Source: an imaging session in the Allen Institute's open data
# Same pictures, different neurons: visual cortex in a mouse that works both running and sitting

This mouse had two ways of doing its job. For minutes at a time it ran while watching for a picture to change. Then it sat still for minutes and carried on earning water. It went through this cycle three times, and each time the excitatory neurons of its visual cortex divided the work anew. Total activity rose only moderately with running, but about a third of the picture-driven cells were strongly turned up or down, and the old pattern came back whenever the old behaviour did.

The exchange appears to have two causes. Cells that come on during running mostly need the running itself. Cells that go off during running mostly follow the eye, which rests in a different position when the mouse runs. Much of what looks like suppression by locomotion may be a picture sliding off a cell's receptive field, the patch of the visual world that it sees.

## The circuit and the experiment

Primary visual cortex (V1) receives signals from the eye through the thalamus and feeds a ring of higher areas. These include the lateromedial (LM), anterolateral (AL) and anteromedial (AM) areas, whose cells generally have larger receptive fields. Excitatory cells in the upper layers carry much of the traffic between them.

The Allen Institute imaged these cells in one adult female mouse, about 11 times a second, using the calcium indicator GCaMP6f. V1, LM and AL were sampled at depths of 175 and 275 µm, and AM at 275 µm only. The upper level lies in layer 2/3 and the lower probably near its border with layer 4. After possible duplicates were set aside, 534 cells remained: 182 in V1, 164 in LM, 151 in AL and 37 in AM.

For an hour, one of eight photographs flashed for 0.25 s every 0.75 s. Licking when the picture changed earned water. The mouse knew these pictures from 25 earlier sessions, but this was the first day on which some flashes, 188 in all, were left out. Five minutes of grey screen came before and after the task, and ten showings of a 30 s film ended the session.

"Activity" below means the summed size of detected calcium events, which mainly reflect bursts of spikes. Measurements come from this one session unless another study is named.

## Running and sitting call on different cells

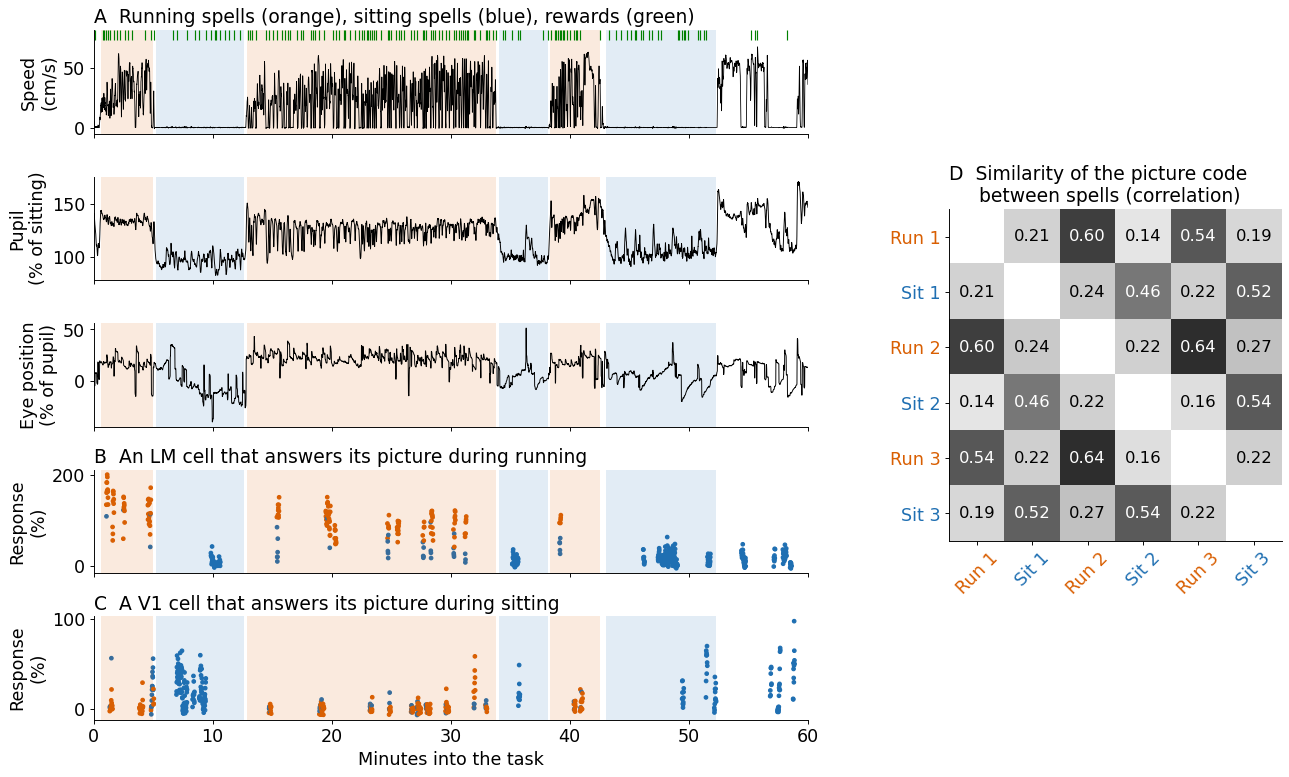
*A: behaviour through the task. B and C: two strong examples. Each dot is the fluorescence response to one flash of the cell's best picture, orange if the mouse was running. D: spells of the same kind share a pattern of responses.*

The running spells added up to 29 minutes, a quarter of it brief pauses, with a typical running speed of 35 cm/s and a pupil 32% wider than during sitting. The sitting spells added up to 21 minutes, and the mouse kept working through them. It caught 80% of changes in running spells and 75% in sitting spells. When sitting it answered sooner (364 against 431 ms), but licked at unchanged pictures twice as often (20% against 10%). In the last eight minutes, outside these spells, it caught only 4 of 23 changes.

In all, 317 cells (59%) had activity locked to the flashes. Of these, 83 answered their best picture at least three times more strongly during running, and 46 at least three times more strongly during sitting. Shuffling the states yields about 23 such cells in total, and a stricter test leaves 81 and 25. Both kinds occurred in V1, LM and AL. Because they pulled in opposite directions, the whole population responded only about 30% more during running.

The pattern of which cell answers which picture therefore alternated. Spells of the same kind correlated at 0.46 to 0.64, and spells of opposite kinds at only 0.14 to 0.27. The first running spell resembled the third, more than half an hour later, far better than it resembled the sitting spell that immediately followed it. Slow drift cannot produce this. The split also held on flashes without licking. Loss of focus is an unlikely cause, since resting brightness differed between states by about 2% or less in nine cells out of ten, and cells still gave occasional large signals in their unfavoured state.

The exchange would matter to any circuit reading these cells. A simple readout trained during running named the picture on 84% of new running flashes, but on only 43% of sitting flashes (chance is 12.5%). Yet one readout trained on both states reached 81% and 66%. The two patterns are thus different but compatible, and a downstream circuit that had met both would not need to switch between them.

Behavioural state is known to alter visual population patterns in ways that can be mistaken for drift (Sadeh and Clopath, 2022, eLife). Here the pattern within a state hardly drifted. On a scale where 1 means identical after allowing for noise, early and late responses in the same state scored 0.98 to 0.99. Running against sitting scored 0.39.

## One group mostly follows the legs, the other the eye

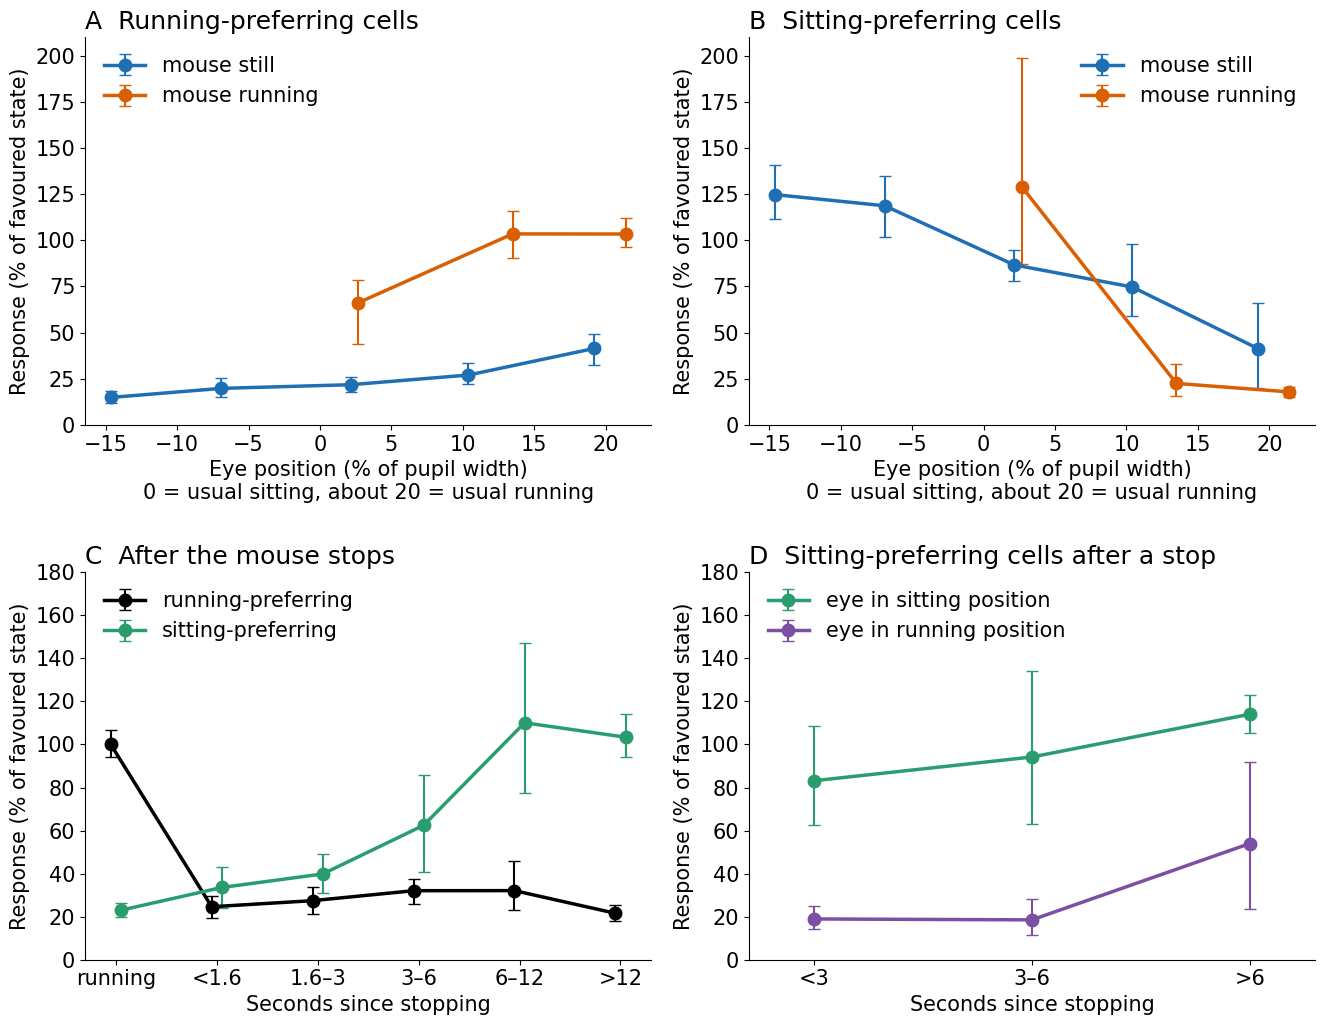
*Responses to each cell's best picture, measured on trials that were not used to sort the cells. Bars show 95% intervals. In A and B, "still" means at least 3 s after stopping.*

During running, the eye sat to one side of its usual sitting position, by about a fifth of the resting pupil's width. When the mouse was still it wandered, and sometimes reached the running position. Those moments help separate the effect of the eye from that of the legs.

Sitting-preferring cells lost most of their response when the eye was there, even though the mouse stayed still. They fell to about 40% of their usual sitting response. Actual running took them further, to about 20%, so it probably adds some suppression of its own. On the 61 running flashes when the eye strayed back to its sitting position, mostly at low speed, they responded roughly as well as in sitting.

Running-preferring cells behaved differently. With the eye in the running position and the mouse still, they gave about 40% of their usual running response, against a full response when the mouse ran. A wide pupil in a still mouse did not restore them either (29%). They were not blind to eye position, however. With the eye in the sitting position they gave about 20% when the mouse was still and 66% when it ran.

Single eye movements pointed the same way. Across 36 quick shifts away from the running position in a still mouse, sitting-preferring cells raised their response to the same picture by about half. Across 13 shifts towards it, they fell by about 40%, though not reliably, while running-preferring cells doubled their response from a low level.

The two groups also kept different time. When the mouse stopped, running-preferring cells dropped to 25% within 1.6 s, while the pupil was still wide. Sitting-preferring cells reached about 60% after 3 to 6 s and their full level after 6 to 12 s. For about three seconds neither group answered well. The lag largely followed the eye. In those first seconds, sitting-preferring cells gave 83% if the eye had already moved back and 19% if it had not. The eye lingered mainly on stops for drinking, so reward and licking may also contribute.

The likely mechanism has two parts. A small eye shift puts different edges of a photograph into each receptive field, so some cells lose their input and others gain it. Running then amplifies a subset of the cells that have input. The first part remains a guess, because receptive fields were not mapped. Larger fields should tolerate a shift better, yet AL and AM were not reliably more stable than V1 and LM. The brain also shifted slightly along with the eye, which hints at a change of posture. Responses followed the eye more closely than this shift, but a signal about eye position or posture could act in a similar way.

An earlier study offers a useful contrast. With eye position restricted, running raised responses in 17% of V1 pyramidal cells and lowered them in only 3% (Dipoppa and colleagues, 2018, Neuron). Stimuli and criteria differed, but the eye could explain why cells that fall off during running were commoner here.

## A change of picture stands out, least of all in upper AL

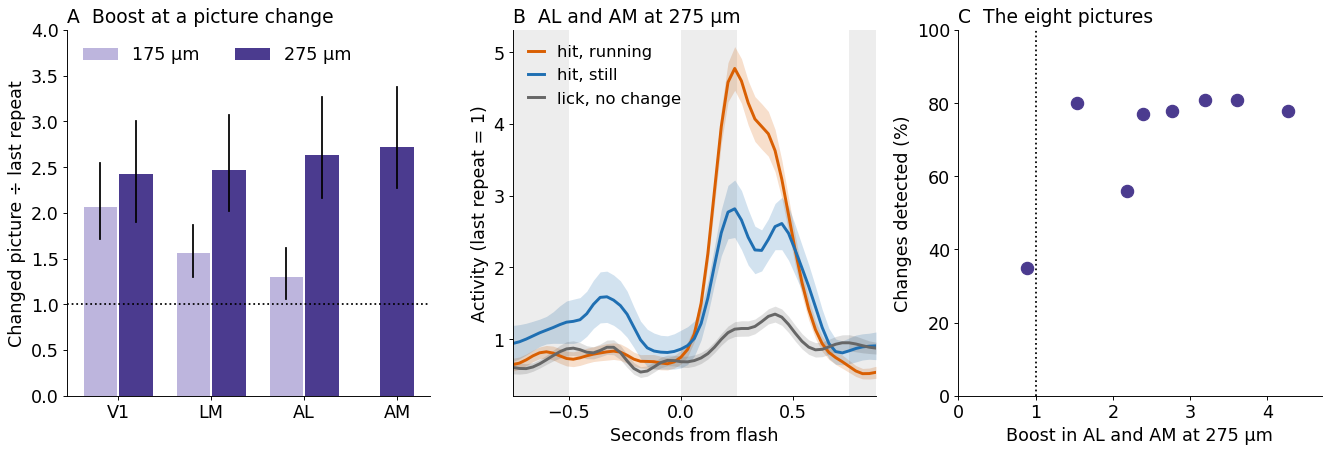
*A: response to a changed picture relative to the last repeat, with 95% intervals. B: time course in the deeper AL and AM cells; grey bands are flashes and a hit is a detected change. C: each dot is one picture.*

A changed picture evoked more activity than the preceding repeat in every area, as is usual in this task. At 275 µm the boost was similar everywhere: 2.4-fold in V1, 2.5 in LM, 2.6 in AL and 2.7 in AM. The surprise was at 175 µm, where it shrank from 2.1 in V1 to 1.6 in LM and only 1.3 in AL. About a quarter of the deeper AL and AM cells individually preferred changes, against 3 of 94 upper AL cells.

Glow from surrounding tissue may inflate these ratios. With that background fully removed, the boosts were 1.9 in deep AL, 1.7 in deep AM and 1.1 in upper AL. The gap between depths survived in AL, but was uncertain in LM and absent in V1. Even in AL it was clear only during running (3.7 against 1.2), and not in the still mouse (1.8 against 1.7).

The signal in deep AL and AM was probably mostly visual. It peaked about 0.25 s after the change, before the typical lick. A typical change-preferring cell there answered only two of the eight pictures strongly. Licks at unchanged pictures came with a boost of only 1.4. Selective adaptation is the simplest explanation: inputs used by the repeated picture weaken, while those for the next picture stay fresh. Why this should differ so much across 100 µm of one patch of AL is unknown.

It is tempting to call this the signal on which the mouse decides. During running, the boost was 4.2-fold on detected changes and 1.3-fold on missed ones. The one picture that gave no boost (0.9) was also the one detected least, on 35% of changes. But in the still mouse, detected and missed changes gave the same boost, 1.7 and 1.8. With picture and state held constant, the difference between them was no longer reliable. These cells report changes, especially during running, but the session does not show that they set the choice.

## The first missing flashes move the mouse more than the cells

An omitted flash lengthens the grey gap from 0.5 to 1.25 s. Although this was new to the mouse, its excitatory cells raised no general alarm. Activity fell to 55% of that on the preceding flash, and was similarly low early and late in the session. Only 1 to 2% of the cells reliably did more during an omission than during a flash.

The clearest was an upper V1 cell whose signal climbed through the gap until the next picture arrived. It did so on 41% of omissions, beginning with the second the mouse had ever seen. It was also 1.7 times more active on the plain grey screen than in the task, which suggests release from suppression by pictures and requires no prediction. Electrical recordings from visual cortex in this task likewise found firing that ramps through the gap, with no response timed to the missing flash (Nitzan and Buzsáki, 2025, Science Advances). Such ramps are prominent in VIP cells, a class of inhibitory neuron not imaged here (Garrett and colleagues, 2020, eLife).

The mouse was affected nonetheless. When it had not licked recently, it licked at about one in ten omissions or ordinary repeats, but at 41% of the flashes that followed an omission (26 of 63). It often treated the returning picture as a change. The deeper AL and AM cells did not: their response was about the same as before the gap, and only 1.3 times as large when the mouse licked. One guess is that the longer gap weakens a memory of the picture held elsewhere. Either way, the mouse can decide to lick without the large boost that a real change brings in these cells.

## A cell's activity in the task says little about the film

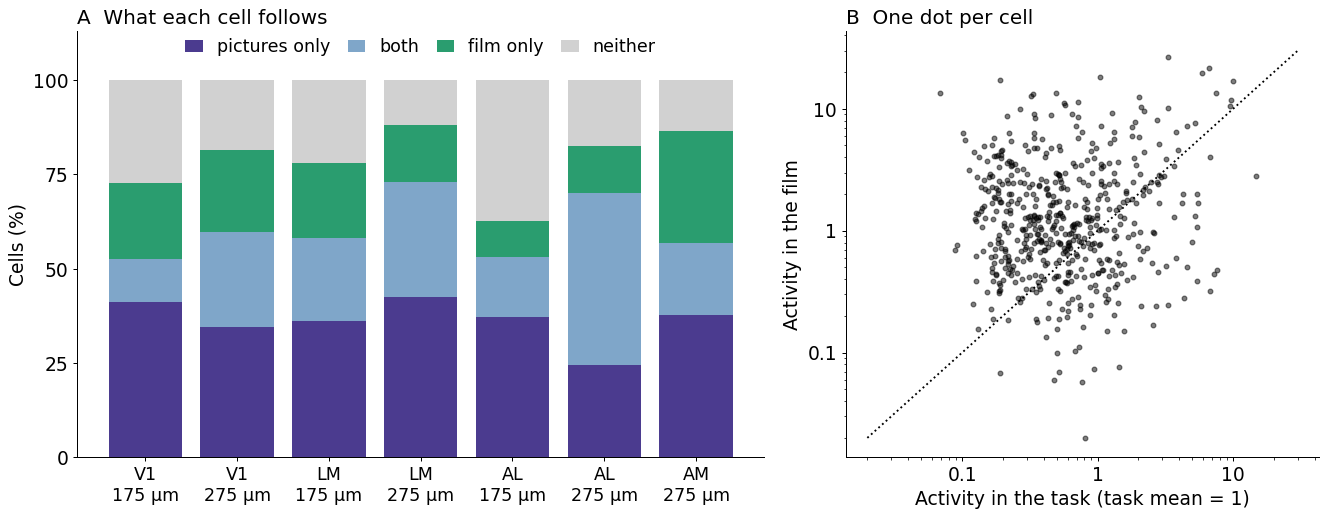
*A: shares of cells with activity locked to the pictures, the film, both or neither. B: each cell's mean activity in the two settings; the dotted line marks equality.*

The film drove 2.2 times as much activity as the task (1.8 with background glow fully removed), and about twice as much or more whether the mouse was running or still. It reliably engaged 217 cells (41%). The mouse tended to run and lick during the same part of each showing, but nearly all these cells still followed the film once speed was allowed for. Of the 217, 122 also followed the pictures, close to the 129 expected if the two properties were unrelated.

Even the ranking from busy to quiet cells was redrawn. A cell's rank in the task correlated with its rank in the film at only 0.03, although a quarter of the busiest tenth stayed on top. Cells silent in both settings go undetected, which probably lowers this figure. The first and last five minutes of the task correlated at 0.52, so the ranking was fairly stable while the stimuli stayed the same. Being a busy cell here seems to depend mostly on a match with what is on the screen.

The film came last and played continuously, whereas the pictures were visible only a third of the time. Its advantage could also come from motion and variety, or from weakened responses to the much-rehearsed pictures. Familiar pictures are known to recruit fewer excitatory cells than new ones (Garrett and colleagues, 2020).

Another 122 cells (23%) followed neither stimulus, or 13% by a more lenient test. They were commoner at the upper level (29%), where signals were somewhat weaker, than at the lower (16%). They were quiet but alive, with a median of 15 clear calcium transients in 71 minutes, against 65 in picture-driven cells. Since five minutes of film revealed 95 cells that an hour of pictures had missed, many of the remainder probably prefer something that was never shown.

## Events are rare, brief and clustered

On a repeated flash, only 2% of cells produced a detected event. On a change, 4% did. The median cell produced 1.2 events a minute, and the busiest tenth of cells supplied 45% of the activity in the task. Among picture-driven cells, 44% followed just one of the eight pictures. The median one answered even its best picture on only 5% of flashes.

Clear transients had a median height of 39% of resting brightness, and one in a hundred exceeded 190%. Isolated ones fell by half in about 0.23 s, a time set largely by the indicator. They came in clusters: the intervals between them varied 1.7 times as much as for random events at a steady rate. About half of that excess arose because a cell's favoured picture and state themselves came in stretches.

These numbers fit cells that sit well below the threshold for bursting until picture, eye position and running all suit them. Such a threshold would also turn a modest change of input into the nearly on-or-off switching described above. Imaging misses many single spikes, so true firing is less sparse than this.

## Neighbours share very little

Cells 30 to 100 µm apart were no more alike in picture preference than cells over 200 µm apart (correlations of 0.005 and 0.007). Running-preferring and sitting-preferring cells were intermingled. Close pairs belonged to the same group 53% of the time, and more distant pairs 52%.

Flash-to-flash fluctuations were shared only faintly once picture and running were allowed for. Correlations averaged 0.011 for near neighbours, just under 0.010 for distant cells at the same depth, and 0.008 across depths or areas. The advantage of nearness was reliable but tiny, and sparse detection keeps all these values low.

This fits the known fine-grained mixing of preferences in mouse visual cortex, where adjacent cells draw on different inputs. It also helps explain why the exchange between running and sitting is easy to overlook. Within a patch of cortex, some cells fall quiet as their neighbours take over, and the average shows only a modest rise.

